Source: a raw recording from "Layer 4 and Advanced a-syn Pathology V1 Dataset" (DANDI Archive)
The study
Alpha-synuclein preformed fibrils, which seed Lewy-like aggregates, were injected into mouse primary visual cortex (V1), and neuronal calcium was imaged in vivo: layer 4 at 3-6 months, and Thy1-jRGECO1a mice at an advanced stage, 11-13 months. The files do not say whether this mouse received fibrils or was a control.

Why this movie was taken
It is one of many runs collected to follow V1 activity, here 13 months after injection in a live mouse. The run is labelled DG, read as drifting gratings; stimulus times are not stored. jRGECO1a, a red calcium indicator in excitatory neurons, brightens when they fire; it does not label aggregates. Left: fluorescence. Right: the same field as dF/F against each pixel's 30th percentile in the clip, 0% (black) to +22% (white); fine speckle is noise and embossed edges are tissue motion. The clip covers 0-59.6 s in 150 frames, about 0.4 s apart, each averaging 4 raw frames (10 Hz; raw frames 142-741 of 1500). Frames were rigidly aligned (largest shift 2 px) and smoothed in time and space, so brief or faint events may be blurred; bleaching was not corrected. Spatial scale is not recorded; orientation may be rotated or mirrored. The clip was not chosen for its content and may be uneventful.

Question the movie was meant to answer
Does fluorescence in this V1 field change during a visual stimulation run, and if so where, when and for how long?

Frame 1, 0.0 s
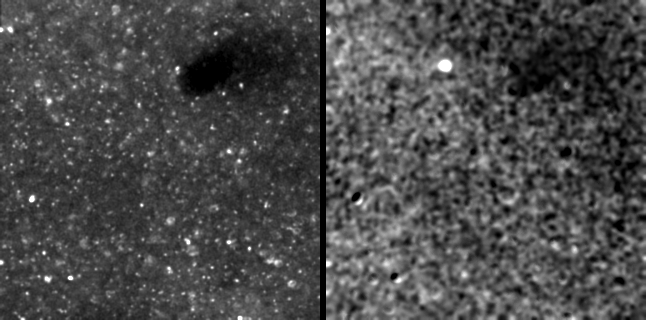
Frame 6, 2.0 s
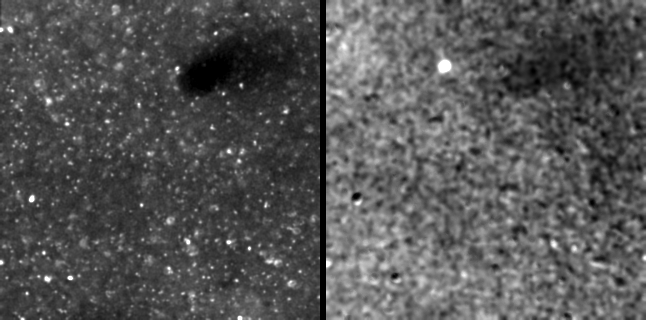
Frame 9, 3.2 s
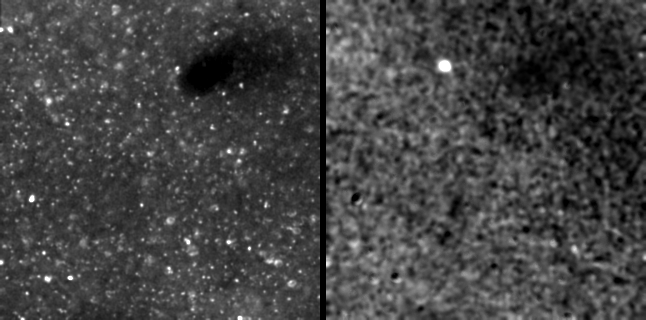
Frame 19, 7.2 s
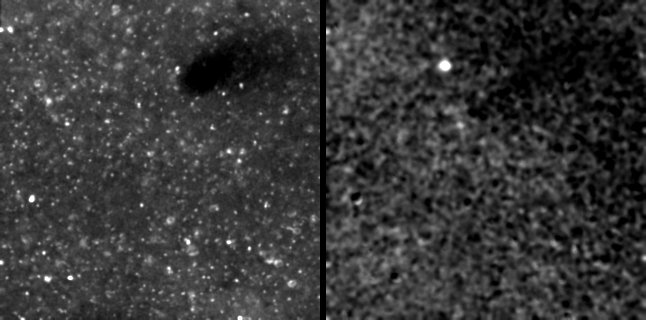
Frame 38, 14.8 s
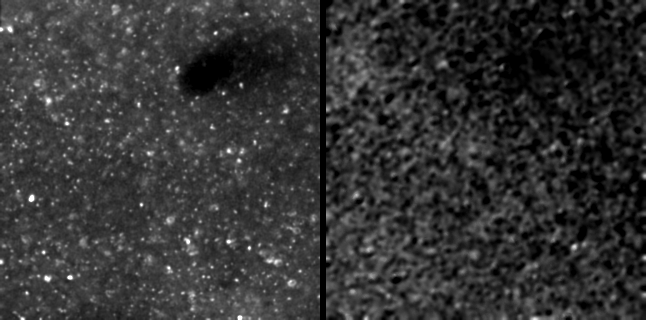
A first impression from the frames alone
One neuron-like site holds a very long signal, then loses it in steps without relighting. Seen: the site is clipped at the top of dF/F from the first frame. In raw fluorescence it starts about twice as bright as nearby neuropil and holds for about 4 s. It then falls to about 0.7 of its starting excess at 7.2 s, 0.6 at 9-11 s, under 0.4 at 12.0 s, 0.2 by 13.6-14.8 s and near 0.1 by 18 s, in place and alone. Established: jRGECO1a loses calcium in well under a second to about a second, so one brief burst does not fit. Inference: firing that weakened in stages, a sustained calcium load in a stressed cell, or slow calcium release from stores. A non-neuronal fluorescent object or cell leaving the plane is also possible. The onset precedes the clip, and treatment is unknown, so this cannot be called pathology.

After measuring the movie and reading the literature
One cell glows for seconds, then fades
In the visual cortex of a living mouse, one cell-sized spot was already bright when the clip began, stayed bright for about 5 seconds, faded in place by about 18 seconds and did not relight, and similar long-lit spots were found in clips from two other mice (six spots) but not in three further clips.

Cause first: it is untested. There is no onset for the main event, no 10 Hz trace, no electrical recording, no second fluorophore and no treatment label. What follows separates what is seen from what is inferred.

Seen. Cortical neurons carrying jRGECO1a usually flash; published Thy1-jRGECO1a half-decays in V1 are 110-180 ms. Here one cell-sized spot is bright at the first frame, holds for about 5 s, falls unevenly, with quicker drops near 5-6 s and 11-12 s, and is at about 13% of its starting excess by 18 s. It does not relight above noise. The change is 68.7 units against a random-site SD of 2.3. It fades in place with near-constant width, while 58 neighbours changed by 3% on average and the surrounding texture stayed correlated at 0.98-0.99. Focus loss, drift and bleaching do not explain it. Discrete 'steps' are not established: bumps between drops are below noise, and the second drop coincides with a half-pixel tissue shift.

It is not unique, but neither is it general. Among cell-sized sites with dF/F above 0.25 in six clips, 7 of 99 stay above half maximum for at least 6 s: this one, 5 of 7 in mouse 1215 and 1 of 1 in mouse 1222. Three clips have none, including the other 13-month run of the index mouse and 85 sites in its 11-month run. On sign-inverted movies the rule gave two false long detections, neither in 1215. Four of the six other long sites switch on within the clip; their neighbours change by a median of 1-3%, although patch correlation dips slightly at two onsets. Two are ring-shaped and one re-rises on its plateau.

Inferred. The simplest reading is a neuron held in a calcium-high state by sustained firing that wanes. Calcium overload or slow clearance, in a stressed or photodamaged cell, is the main rival, and the smooth plateau at 1215 (14,68) fits it as well. Averaging could merge bursts into a plateau, so tonic and bursting drive cannot be told apart; it is unlikely to have created an 11 s signal, because the same processing gives about 1.6 s events in the same mouse.

No source paper was found. The nearest opened study found unchanged transient kinetics in fibril-seeded cortex; slice work shows self-terminating firing lasting seconds. I call this a new case of a known kind. Pathology cannot be claimed. The decisive check is the 10 Hz trace over all 1500 frames in every mouse, with treatment labels.

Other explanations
1. Calcium overload or slow clearance in an unhealthy cell (stress, age, fibrils, photodamage or heating): about 23%. For: length, isolation, and a smooth 25 s plateau in 1215 (14,68), dF/F up to 1.4, which shows no re-rises. Against: the main site returns close to baseline. Calcium alone cannot separate this from firing.

2. Response to run, screen or laser onset: about 6% as full cause. For: the clip starts 14.2 s into the run; two of five 1215 sites also start high and fall, from 3.5 s into that run; the main field dims early too. Against: four of six other long sites switch on within the clip.

3. Non-neuronal, ectopically labelled cell or passing object: about 8%. Against: static, in place, soma-sized. Not excluded by any cell marker.

4. Focus shift, drift, bleaching, clipping or splice: about 3%. Against: checks. For: a lateral jolt at 10.4-11.6 s, and in 1215 the patch correlation across two onsets is slightly lower than at matched lag (0.972 and 0.971 against 0.98).

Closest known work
Nearest opened: PMC8643497 (passages opened). Striatal PFF seeding, awake S1, GCaMP6s. Same: two-photon single-cell calcium in PFF cortex; reports more frequent and larger transients. Differs: isolated transient decay was unchanged, slow drift was subtracted. It cites a transgenic model with slower decay (not opened).

PMC6181368 (passages opened): Thy1-jRGECO1a lines, V1, gratings. Same indicator, promoter and area; half-decay 110-180 ms in anaesthetised mice, lysosomal accumulation described. The passages read show no 10-s events.

PMC11630621 (passages opened): rat prefrontal layer 2/3 slices; plateau potentials with firing for several seconds, some slowing and self-terminating. Similar in kind; differs in being slice, drug-driven and voltage.

PMC11452489 (passages opened): plateau depolarisations drive calcium signals, a few hundred ms, in culture.

PMC8651654 (title/abstract only): aberrantly active neurons persisting over weeks in Alzheimer's mice; a different timescale.

Left as new: only the in vivo cases themselves, of 6 to about 25 s in Thy1-jRGECO1a V1 at 13 months.

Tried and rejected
Focus or drift: rejected for the main site by 58 neighbours and patch correlation; onsets elsewhere by 28-42 neighbours each. Whole-field bleaching: too small. Saturation: main site unclipped in the left panel; 1215 (14,68) and (259,51) and 1222 (132,281) have pixels at the display maximum in or beside the disk, so their plateau tops may be flattened. Single-exponential decay: poor fit. Relight bumps: below null. Strict staircase: not separable from a smooth uneven decline.

Processing: 4-frame averaging and 1-2-1 smoothing blur by about a second and could merge separate bursts into a plateau, hide 10 Hz structure and soften steps, but did not turn events of about 1.6 s into 10-s ones elsewhere. Rigid alignment leaves sub-pixel motion. The excerpt hides the main onset. Percentile dF/F sets zero but my traces use the fluorescence panel.

Errors corrected: a 48.8 s duration was a clip-edge bug, replaced; a check's script failed midway and was redone in a check. My first filing counted 6 sites of at least 10 s in 1215; one was weak (0.19), and the count is now 5 at dF/F >0.25.

